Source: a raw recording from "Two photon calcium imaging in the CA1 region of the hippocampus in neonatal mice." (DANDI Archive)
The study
The authors image hippocampal area CA1 with a two-photon microscope in unanaesthetised, head-fixed mouse pups 5 to 12 days old, usually recording spontaneous movements at the same time. They ask how the activity of pyramidal cells and inhibitory interneurons relates to the pup's movements, and whether this changes with age.

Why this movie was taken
It is one of many recordings of spontaneous activity, not chosen for what it shows, so it may be uneventful. The pup is a postnatal day 9 GAD-Cre mouse; a Cre-dependent virus injected at birth expresses axon-targeted GCaMP6s in GABAergic neurons. The single grey panel shows its fluorescence in the CA1 pyramidal cell layer; brightening reports calcium rises in active axons. No stimulus is given. Recorded movements: startles at 17.0-18.1 s; twitches at 7.9-9.8, 21.2, 22.2, 27.4, 35.5, 36.7, 39.7, 49.4, 52.8, 55.0, 56.5 and 57.0 s. The clip is a 59.6 s excerpt (209 frames, about 0.29 s apart), each averaging 2 raw frames acquired at about 7 Hz. It is motion-corrected, trimmed, lightly smoothed and shown at fixed contrast. Scale not recorded. Body movements can shift the focal plane, so brightness changes or disappearing structures need not be calcium signals.

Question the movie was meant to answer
When and where does calcium change in the inhibitory axons, and is there any relation to the pup's movements?

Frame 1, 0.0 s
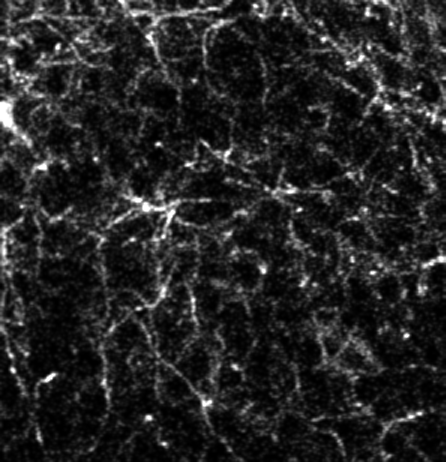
Inhibitory interneurons are threading their axons through the CA1 pyramidal layer of a nine-day-old pup, building the perisomatic network that will control when pyramidal cells fire. Only GABAergic neurons carry the axon-targeted GCaMP6s, so the rounded dark gaps are probably unlabelled pyramidal cell bodies, with fine beaded processes curving around several of them; the beads are likely varicosities, where GABA is released. When an interneuron fires, spikes invade its arbor and open voltage-gated calcium channels. GCaMP6s should then brighten along connected branches within a few hundred milliseconds and fade over a second or more, so closely spaced spikes will merge.

In neonatal rats, startles and twitches trigger hippocampal early sharp waves, probably through sensory feedback, although these waves also arise without any movement (PMC10217913). The recording asks whether these inhibitory axons are recruited around such movements.

The arbor is densely visible, with many branches, including fine ones, clearly lit, and no movement is recorded until 7.9 s. A branching process and a thick, soma-like structure at the field edge are brightest, but a single frame cannot separate raised calcium from strong expression, thicker processes or good focus. Whether this is rest or recent firing is therefore open.

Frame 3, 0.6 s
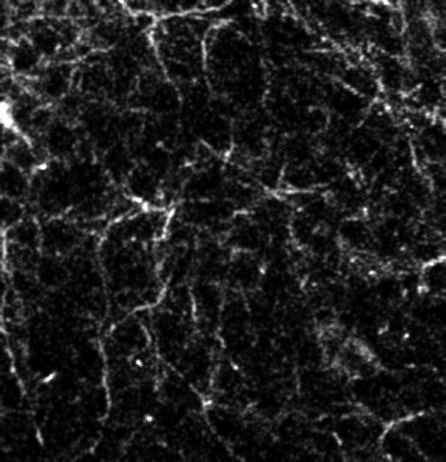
The interneuron axons dim together by about a quarter over these 0.6 s, which suits calcium draining after shared firing before the clip at least as well as a shift of focus. The loss is nearly uniform: the central trunk, the axons along the upper edge, the side branch and the thin processes curving around nearby dark gaps all fall by roughly a fifth to a quarter, while their arrangement hardly changes. Calcium clearance in many arbors, with GCaMP6s decaying over a second or so, would look like this. Only the soma-like structure seems to hold, and it is too bright to judge.

Focus probably contributes a little, because a single bead sharpens inside a faint ring without a connected branch lighting up. A uniform loss of focus over the whole field could also imitate a shared calcium fall.

No branch-wide calcium rise appears, and no movement is recorded here, so any firing that preceded the decline cannot be tied to a recorded twitch.

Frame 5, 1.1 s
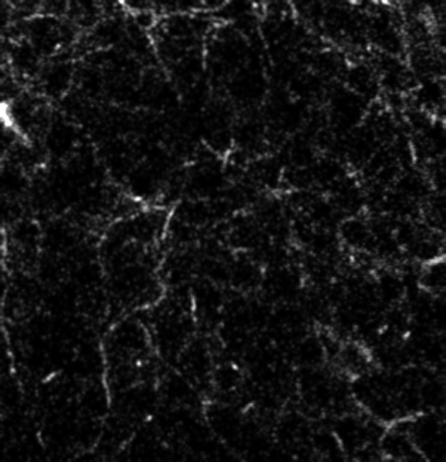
The labelled axons keep dimming across the whole field, and the fall looks increasingly like calcium draining from many interneuron arbors at once, mixed with some change of focus. The signal has fallen to less than half its first level by 1.1 s, progressively through 0.6 and 0.9 s, and the loss spans separate branches: the central branching process, its side branches and the fine mesh beside the soma-like structure. That pace would suit GCaMP6s decaying after shared firing before the clip, as calcium is pumped out of the axons and the sensor releases it.

Focus still contributes, because a few processes dim much less than their neighbours, including a loop around a dark gap near the field edge and a short isolated segment. A plane with fewer labelled axons could also look dimmer overall. The soma-like structure is too bright to judge. No branch lights up, and no movement is recorded, so nothing yet links these axons to behaviour.

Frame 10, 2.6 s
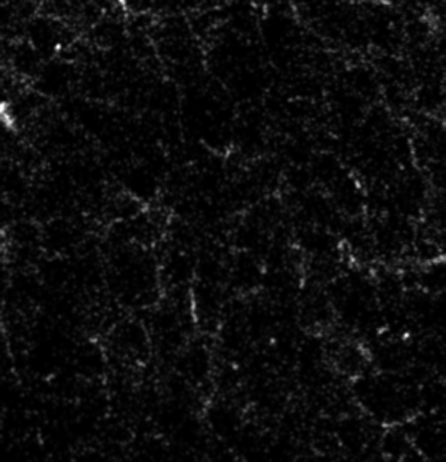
The interneuron axons go on losing signal without any branch firing anew, probably settling toward a low-calcium state after activity that preceded the clip. The long central process is still traceable at 1.4 s, then fades over the next second until only its branch point and broken stretches stand out at 2.6 s; the upper branches and the neurite of the soma-like structure fade too. A decline spread over separate arbors and lasting a couple of seconds suits calcium clearance and slow GCaMP6s unbinding.

Focus is still changing, though. A short isolated segment and a few beads barely dim, while a process entering from the field edge becomes traceable further inward as the loop beside it fades. Neighbouring pieces exchanging visibility fit a plane moving through the mesh better than spikes invading an arbor.

This dim state is probably a better baseline than the first frame. With no movement recorded yet, the decline cannot be tied to a recorded twitch.

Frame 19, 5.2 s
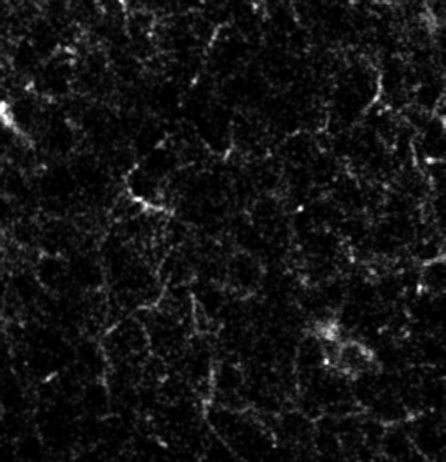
The interneuron axons regain signal after a low point at about 3.4 to 4.0 s, probably through returning focus combined with possible new firing in some arbors. The soma-like structure dims and recovers along with the fine mesh, which suggests that tissue displacement contributed to the trough. My previous note was therefore wrong to favour the dim state at 2.6 s as a baseline.

From 4.3 s the recovery is uneven. A process curving around a dark gap is faint at 4.6 s and strongly lit along a continuous stretch by 5.2 s, as spikes invading a branch and opening its calcium channels could produce. A ring around another gap, with a diffuse patch beside it, also brightens stepwise; it may be perisomatic axon or a labelled cell body with an unlabelled nucleus. However, beads and short segments appear where none were traceable while others vanish, so a moving plane still competes with calcium. No movement is recorded here, so any firing would be spontaneous with respect to recorded twitches.

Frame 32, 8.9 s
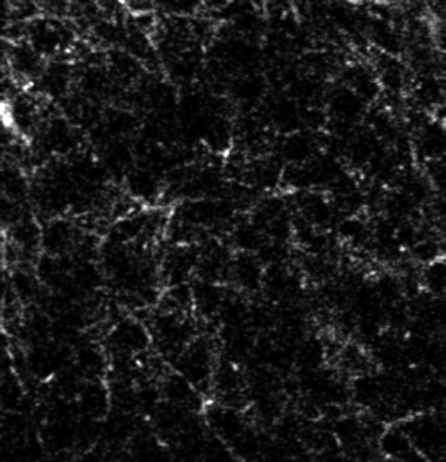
Many interneuron axons brighten together during the twitch bout that began at 7.9 s, making this the first plausible movement-linked recruitment. The arbors are still dim at 8.3 s, but their signal nearly doubles by 8.9 s, when long connected branches stand out in several regions, along with the fine mesh between them. A rise this fast and widespread would suit many GABAergic cells firing nearly together and admitting calcium throughout their arbors. In the pup, sensory feedback from the twitch may supply the shared drive, which would deliver broad inhibition to pyramidal cells.

The twitch probably also moved the tissue. The ring drops abruptly between 8.0 and 8.3 s, before the axons brighten, so the plane seems to shift at the start of the bout. Previously untraceable processes then appear, and a plane richer in axons could explain part of the rise.

Before the bout, the process curving around a dark gap faded mostly between 5.2 and 6.3 s, compatible with a local calcium transient, although its upper arc disappeared unevenly. A smaller rise at 6.9–7.7 s, clearest in a long descending axon, came and went before any recorded movement.

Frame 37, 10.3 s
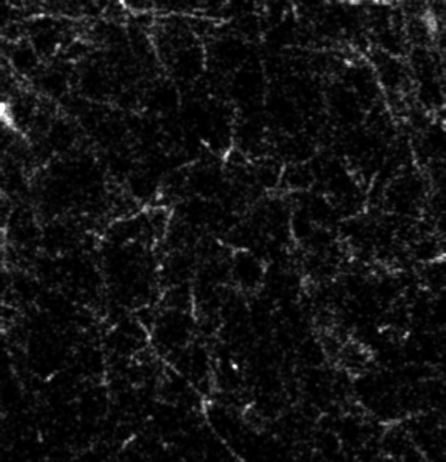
The interneuron axons hold their raised signal through most of the twitch bout, which ends at 9.8 s, then dim across much of the field by 10.3 s. The central branching process is brightest around 9.2 s and fades in steps, and the mesh beside the soma-like structure thins over the same second. That course would fit a burst of shared firing, followed by calcium extrusion and slow GCaMP6s unbinding once twitch-related drive wanes. It modestly supports the recruitment I proposed at 8.9 s.

The decay does not settle the matter, because the arbors do not fall together. As the long vertical branches fade, a process in the upper mesh resolves into a continuous line, a short forked segment emerges, and a partial ring appears around a dark gap, probably an unlabelled pyramidal cell body. Late firing in a few axons could contribute, but this exchange suggests that the plane is also drifting during and just after the twitches, so the size of any calcium response remains uncertain.

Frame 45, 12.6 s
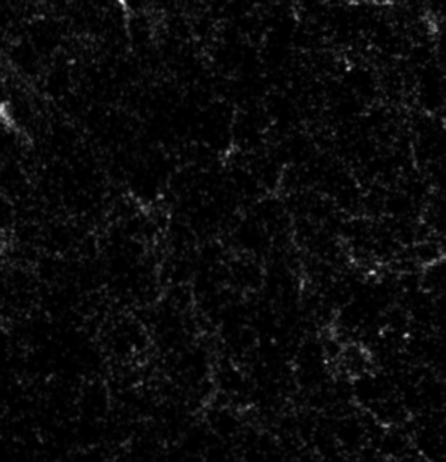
The interneuron axons sink back toward their dim, pre-twitch appearance over these 2.3 s, and by the end fall below it, with no recorded movement and no clear new branch-wide firing. The horizontal axons at the upper edge and the arms of the central branch point fade in steps, and the diagonal process below, still continuous at 10.6 s, is nearly gone by 12.3 s. A decline spanning separate arbors in the seconds after the bout suits calcium being pumped out of the axons while GCaMP6s slowly releases it.

The ring and its diffuse patch become more noticeable by 12.3 s only because the axons around them have faded faster; they dim too, as does a process at the opposite edge from the soma-like structure. The ring therefore gives no sign that the tissue relaxed back to its depth before the bout. Structures as different as the ring, the soma-like structure and the axons all lose signal, so either calcium falls widely or the plane drifts away from all of them. Calcium clearance probably contributes, but how much remains unresolved.

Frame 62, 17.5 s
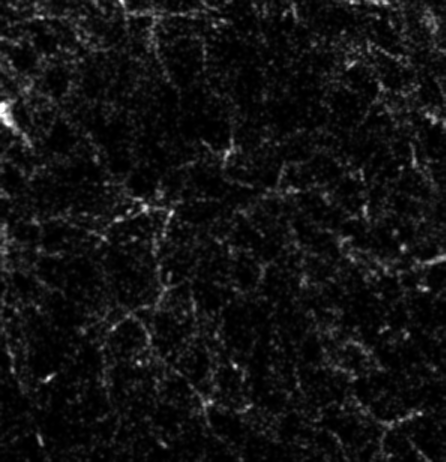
A second broad rise in the interneuron axons follows the startle that began at 17.0 s, strengthening the case for movement-linked recruitment. Branches dim but traceable at 16.6 s are much brighter by 17.5 s, and the central branches roughly double: the central branching process, its beaded side branch, the long process descending to the arc around a dark gap, and separate axons along the upper edge. Brightening along branches already in view suits spikes opening calcium channels throughout several arbors. Startle-related motor or sensory drive could probably recruit them together, delivering broad inhibition to pyramidal cells.

Displacement may still contribute. The ring had faded to a low by 16.9 s, before the startle, and brightens modestly with the axons instead of being lost as it was near 8.3 s, so a move away from it does not explain the rise. The earlier changes are less informative: the soma-like structure, ring and axons all dim at 13.5 s and recover by 14.3–15.8 s without recorded movement, probably mostly through focus. The side branch's modest peak at 15.8 s might be spontaneous firing.

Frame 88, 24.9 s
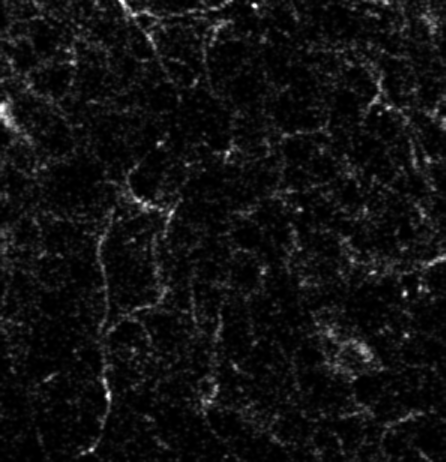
The interneuron axons fade after the startle, rise together right after the first of two twitches, then show a different pattern without recorded movement. The fall to a low at 20.6 s fits calcium clearance.

The axons begin to brighten at the 21.2 s twitch and about double by 21.8 s, when the central branches, upper-edge axons and beaded processes near the opposite edge are all lit. They are already falling when the 22.2 s twitch comes, and that twitch adds no second rise; most of the signal is lost by 23.8 s. This order suits feedback from the first twitch recruiting many GABAergic cells, with the second finding them less responsive or being weaker. The slight increase in the frame of the twitch itself means that an earlier start cannot be excluded. The ring becomes visible as the axons peak and the soma-like structure brightens too, so focus may contribute.

At 24.9 s a long process, only faint before, is lit almost continuously, and a beaded arc cups a dark gap, probably a pyramidal cell body. Spontaneous firing of one interneuron could fill such a branch with calcium. However, the arc replaces the side branch seen at 23.8 s while the ring strengthens, so a plane shift probably exposed part of this arbor.

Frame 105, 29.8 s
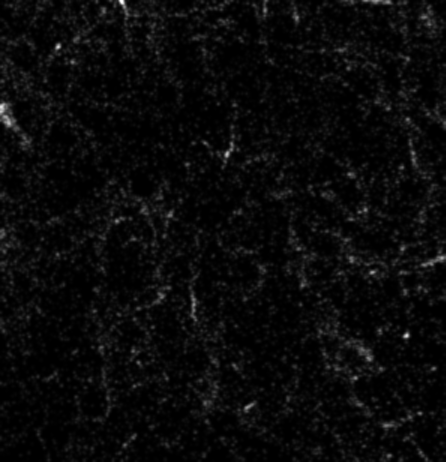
The interneuron axons go through two broad rises, only one of them beside a recorded twitch, and then sink to one of their dimmest states so far. By 25.8 s, without recorded movement, the mesh near the soma-like structure and a diagonal process joining the lower branches have brightened, and much of this persists at 26.6 s. Spontaneous network drive could recruit several interneurons this way, so broad rises are not exclusive to recorded movements.

Around the 27.4 s twitch the arbors are at a low, and a beaded segment is briefly exposed, probably by tissue displacement. By 28.1 s the central branches, upper axons and soma-like structure brighten together, while the ring stays nearly steady and the branches keep their arrangement. Brightening of the same branches in an almost unchanged plane makes this one of the better-supported twitch-linked calcium rises.

About half the rise is gone by 28.9 s, a pace that GCaMP6s can follow if firing stops; in sensory neurons its decay time constant after a spike is about 0.7 s (PMC5898788). By 29.8 s calcium has probably fallen in many axons, but the ring and soma-like structure dim too, while a short vertical segment persists, so focus again confounds the low.

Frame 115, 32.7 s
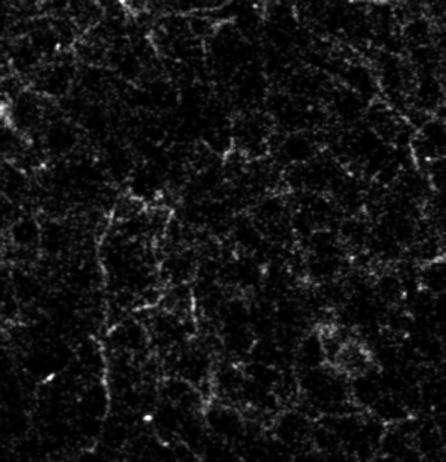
The interneuron axons stay near their dim state for about two seconds, then many brighten within roughly 0.6 s, either through spontaneous shared firing or because a different plane comes into view. No movement has been recorded since the 27.4 s twitch, so any drive would arise within the developing hippocampal network or its inputs.

Between 32.1 and 32.7 s, a long axon visible only in faint pieces lights along most of its length together with an oblique branch that appears to join it, while distant axons near the upper edge also rise. This could be spikes opening calcium channels throughout several arbors, which would probably deliver broad inhibition to pyramidal cells.

The rise is not confined to axons, however. The ring, faint at 31.8 s, nearly doubles and its diffuse patch returns with it, the central branches and short vertical segment brighten as well, and a bright spot absent at 32.1 s appears. The whole arrangement of lit structures changes more than across most other rises, so the plane has probably moved toward the depth that contains the ring and this axon. Calcium may add to the rise, but this is not a clean spontaneous transient.

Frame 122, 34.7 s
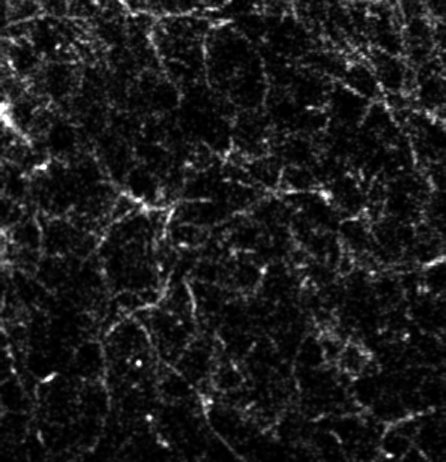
The interneuron axons go through one rise in a long axon, then a different and broader rise about a second before the next recorded twitch. The long axon that lit at 32.7 s peaks around 33.0–33.2 s and loses about a third of its signal by 34.1 s. That course fits a calcium transient, but the soma-like structure dims while this axon is bright and recovers as it fades. Opposite changes like these suit a plane that tilts or shifts toward the axon and back, so spontaneous firing here remains only possible.

From 34.1 to 34.7 s, the central branches, upper-edge axons, a horizontal process and the soma-like structure's neurite all brighten strongly, while the long axon stays at a moderate level. Feedback from the 35.5 s twitch cannot cause this rise; internally generated or pre-movement drive, or an undetected movement, might. Different interneurons may be recruited in the two episodes.

The ring keeps nearly the same strength during this second rise, and most branches keep their courses, which favours real calcium entry. A new bright bead and an oblique branch on a different course beside the fading axon show that some displacement still contributes.

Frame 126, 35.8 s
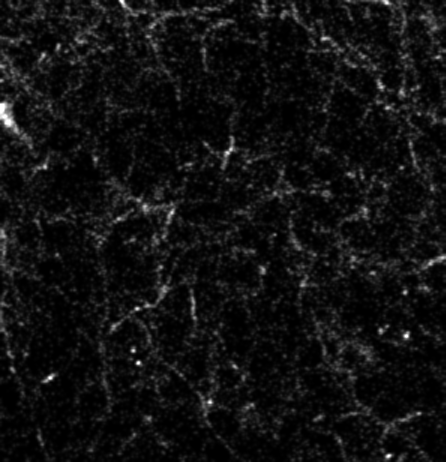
The interneuron axons hold their raised signal for about half a second and then lose it around the 35.5 s twitch, so this rise peaks before the recorded movement instead of following it. The central branching process and the arc with its descending branches stay strong through 35.0–35.2 s, compatible with calcium remaining high after shared firing. They are already weaker by 35.5 s and much more so by 35.8 s, with no twitch-evoked brightening yet, though GCaMP6s rises slowly enough that a response may still appear.

Calcium clearance probably accounts for much of the fall, which is no faster than this sensor can decay once firing stops. However, the soma-like structure's neurite and the ring fall too. Meanwhile a small branch point above the horizontal process sharpens from 35.2 s as its neighbours fade, and new beads appear at 35.8 s. One axon could be firing separately, but the plane probably also shifted around the twitch, so this fall says little about inhibition switching off.

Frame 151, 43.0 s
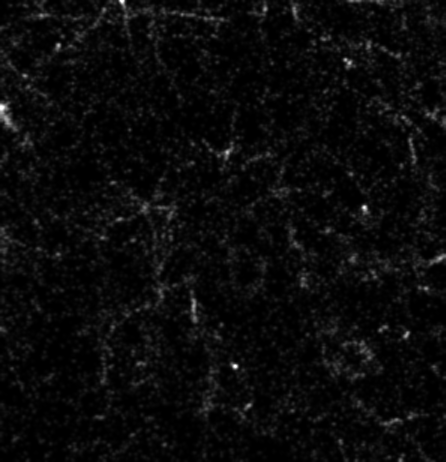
The interneuron axons are at a low at 37.0 s, then go through two separate broad rises: one just after the 36.7 s twitch and one that peaks just before the next. By 37.5 s the central branches have about doubled, and the upper-edge axons, beaded side branches and the soma-like structure's neurite brighten with them. This delay of under a second suits sensory feedback from the 36.7 s twitch. The signal then falls back by 38.7 s, as calcium clearance would produce.

The second rise begins at about 39.0 s and peaks by 39.5 s in the central branches, upper-edge axons and mesh. Feedback from the 39.7 s twitch cannot have started it; spontaneous or pre-movement drive could. The branches keep their courses through both rises and the ring is faint throughout, so a large change of plane is not needed to explain either.

A small further rise at 40.7 s, with the ring slightly more visible, could be a weak response to the 39.7 s twitch or refocusing. The arbors then dim by 41.8 s and further by 43.0 s, while the vertical segment persists. Calcium clearance probably contributes to this fall, though the soma-like structure dims too, so focus remains involved.

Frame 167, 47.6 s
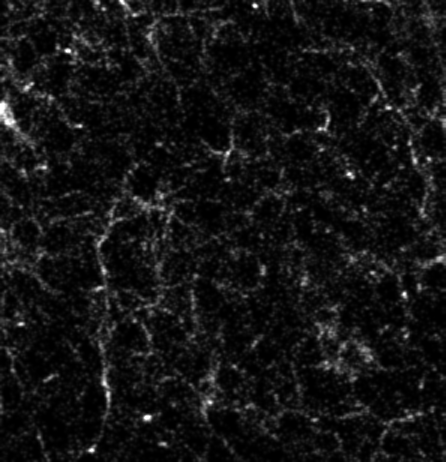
The interneuron axons go through two small, partial rises, then brighten widely by 47.6 s. No movement is recorded here, and this last rise precedes the 49.4 s twitch by almost two seconds, so sensory feedback from that twitch cannot explain it. Spontaneous network drive may recruit several GABAergic cells.

The first rise, at 43.8–44.7 s, mainly involves the central branches and the link toward the nearby branch point. It fades by 45.3 s, compatible with brief firing in a subset of axons. The second, briefer one at 46.1 s is diffuse, with no branch lighting along its length, and comes as the ring grows to about three times its strength at 43.0 s; it is probably mostly a drift of the plane.

After another low at 46.7 s, a long descending axon lights almost continuously beside the central branches, while a distant process joins the formerly isolated vertical stretch near the opposite edge. Spikes admitting calcium throughout these arbors could do this within a second. The central branch point keeps its place, which argues against a complete change of plane. However, the ring brightens with the axons from 47.3 s, earlier beads vanish, and new beads and a hooked segment appear, so displacement probably inflates the rise.

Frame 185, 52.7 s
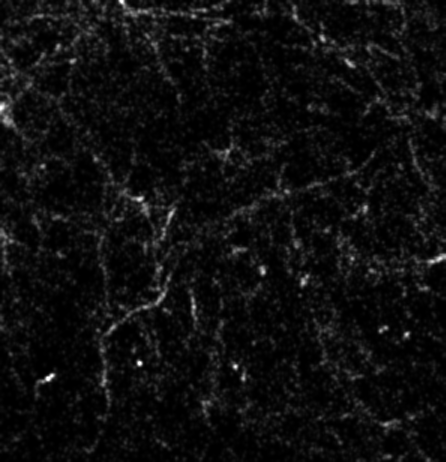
The interneuron axons hold their broad rise through the 49.4 s twitch with little change, then lose it over the following three seconds. The central branches are already strong at 48.4–49.3 s and edge slightly higher by 49.9 s, so the shared firing behind this rise, if that is what it is, began before sensory feedback from that twitch, which adds little. The long descending axon peaks earlier and fades first. The central branches stay raised until about 51.3 s and then fade through 51.9 to 52.7 s, as calcium clearance and GCaMP6s decay would produce.

The twitch does appear to shift the plane. The ring, sharp around its dark centre at 49.3 s, loses more than half its signal by 50.1 s and does not return clearly, while the total axon signal hardly changes. Loss of the ring can therefore mark displacement without a matching change in the axons. An oblique branch already emerging before the twitch stays bright as its neighbours fade, and by 52.7 s a long diagonal process is traceable across the mesh. Selective firing could light either, but the dimmer soma-like structure and missing ring favour displacement, so this low is not a clean measure of silence.

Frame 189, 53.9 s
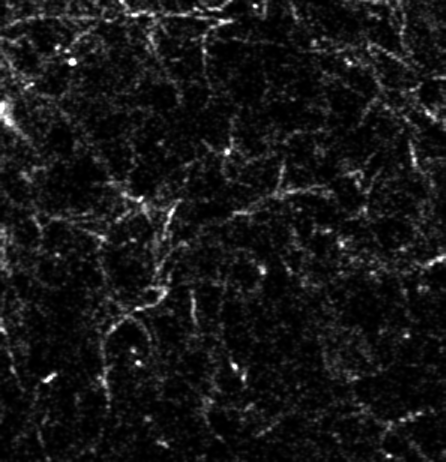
Many interneuron axons brighten after the 52.8 s twitch, which is compatible with movement-linked recruitment ending the low described at 52.7 s. The arbors are still mostly dim at 53.0 s. By 53.6 s the upper-edge axons and the soma-like structure with its neurite have gained signal, and by 53.9 s the central branches and the horizontal processes running to them are brighter too. That delay of up to about a second suits sensory feedback driving several GABAergic cells, with GCaMP6s rising slowly as calcium accumulates. Unlike the rises that preceded the 39.7 and 49.4 s twitches, this one follows its movement.

The plane is also moving. The far end of the long diagonal process vanishes while its side branch brightens, a bead grows from 53.0 s without a connected branch lighting, and a small loop appears at the bend of the descending axon. The short vertical segment brightens and dims on its own course, already peaking at 53.3 s, so displacement probably adds to the calcium signal unevenly.

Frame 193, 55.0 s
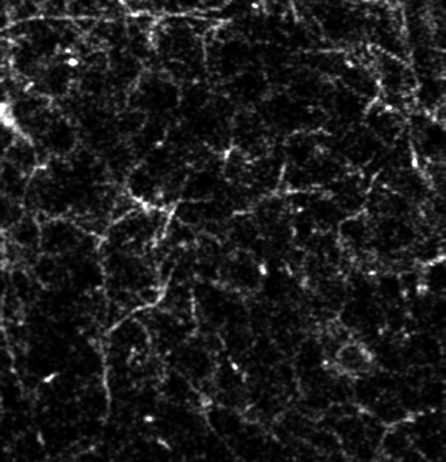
The interneuron axons go on brightening for almost a second after 53.9 s and then level off, while the tissue probably settles back toward its earlier depth. The whole field gains about a third by 54.7 s, and the central branches and upper-edge axons reach their strongest level since the dim state at 52.7 s, as continued firing, or slow GCaMP6s summing over many spikes, would allow. The upper-edge axons weaken slightly by 55.0 s, and the descending axon is little changed or slightly brighter.

Part of this brightening looks like refocusing. The ring, missing since about 50.1 s, emerges from a diffuse patch by 54.7 s and is clear around its dark centre at 55.0 s. Meanwhile the soma-like structure's neurite becomes traceable to a branch much further along, the arms of the central branch point join up, and a bent process near the opposite edge becomes continuous. The loop on the descending axon disappears, so calcium alone cannot explain the pattern. Part of the rise linked to the 52.8 s twitch was therefore probably this return of the plane. These changes begin before the 55.0 s twitch, so its feedback did not start them.

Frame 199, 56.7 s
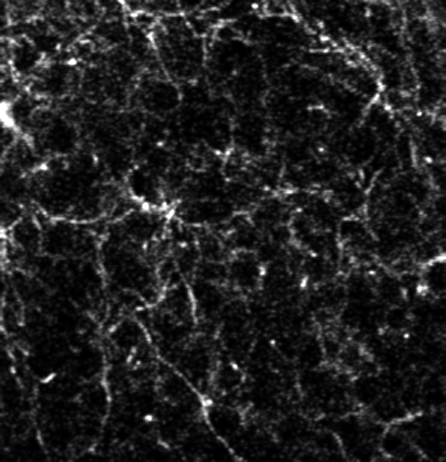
The interneuron axons dim modestly between 55.3 and 55.9 s, after the 55.0 s twitch, then many brighten together around the 56.5 s twitch, so the first of these twitches evokes no prompt shared firing. Upper-edge axons and central branches lose about a fifth of their signal, as partial calcium clearance after the earlier rise could produce, but stay far above their earlier lows. By 56.2 s they have partly recovered. This start precedes the 56.5 s twitch, so spontaneous drive or a late response to the 55.0 s twitch is more likely than that movement's feedback. The ring also dims at 55.6 s and is distinct again at 56.2 s, so a brief change of focus could share in this dip and recovery.

The rise grows through 56.7 s: an upper axon arching toward the opposite edge and a long diagonal process light almost continuously, as spikes filling whole branches would do. Twitch feedback may add to this late stage, but displacement probably does too. The ring blurs, the bend of the descending axon weakens, and a smooth link from the central branches, emerging since 55.9 s, replaces the forked course seen at 55.0 s.

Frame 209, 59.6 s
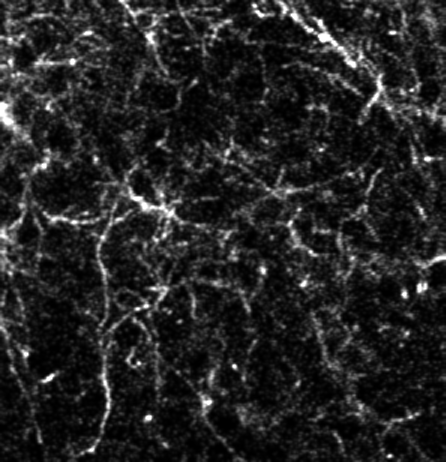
The interneuron axons keep a high but redistributed signal for more than two seconds after the 57.0 s twitch, the brightest sustained state since the clip began, probably combining continued firing in some arbors with a lasting change of focus. A long axon descending from the central branches, dim at 56.7 s, strengthens in steps through 57.6 and 58.2 s, becomes almost continuous by 58.7 s and remains strong at the end. Repeated spikes could keep calcium high along it, perhaps driven by feedback from the paired twitches or by the network itself. In the last frame the central branches and upper-edge axons rise again, without a recorded movement.

Displacement is also clear. The long diagonal process fades as this axon brightens, its link to the central branches emerges beside them, and by 58.7 s the beaded upper axon has given way to a thick, straight process. The ring has not re-formed.

Across the clip, six broad rises begin at or within about a second after recorded movements, at 7.9, 17.0, 21.2, 27.4, 36.7 and 52.8 s, but a larger number begin apart from or before them. The relation to movement is at most partial, and several apparent responses remain uncertain because of focus.

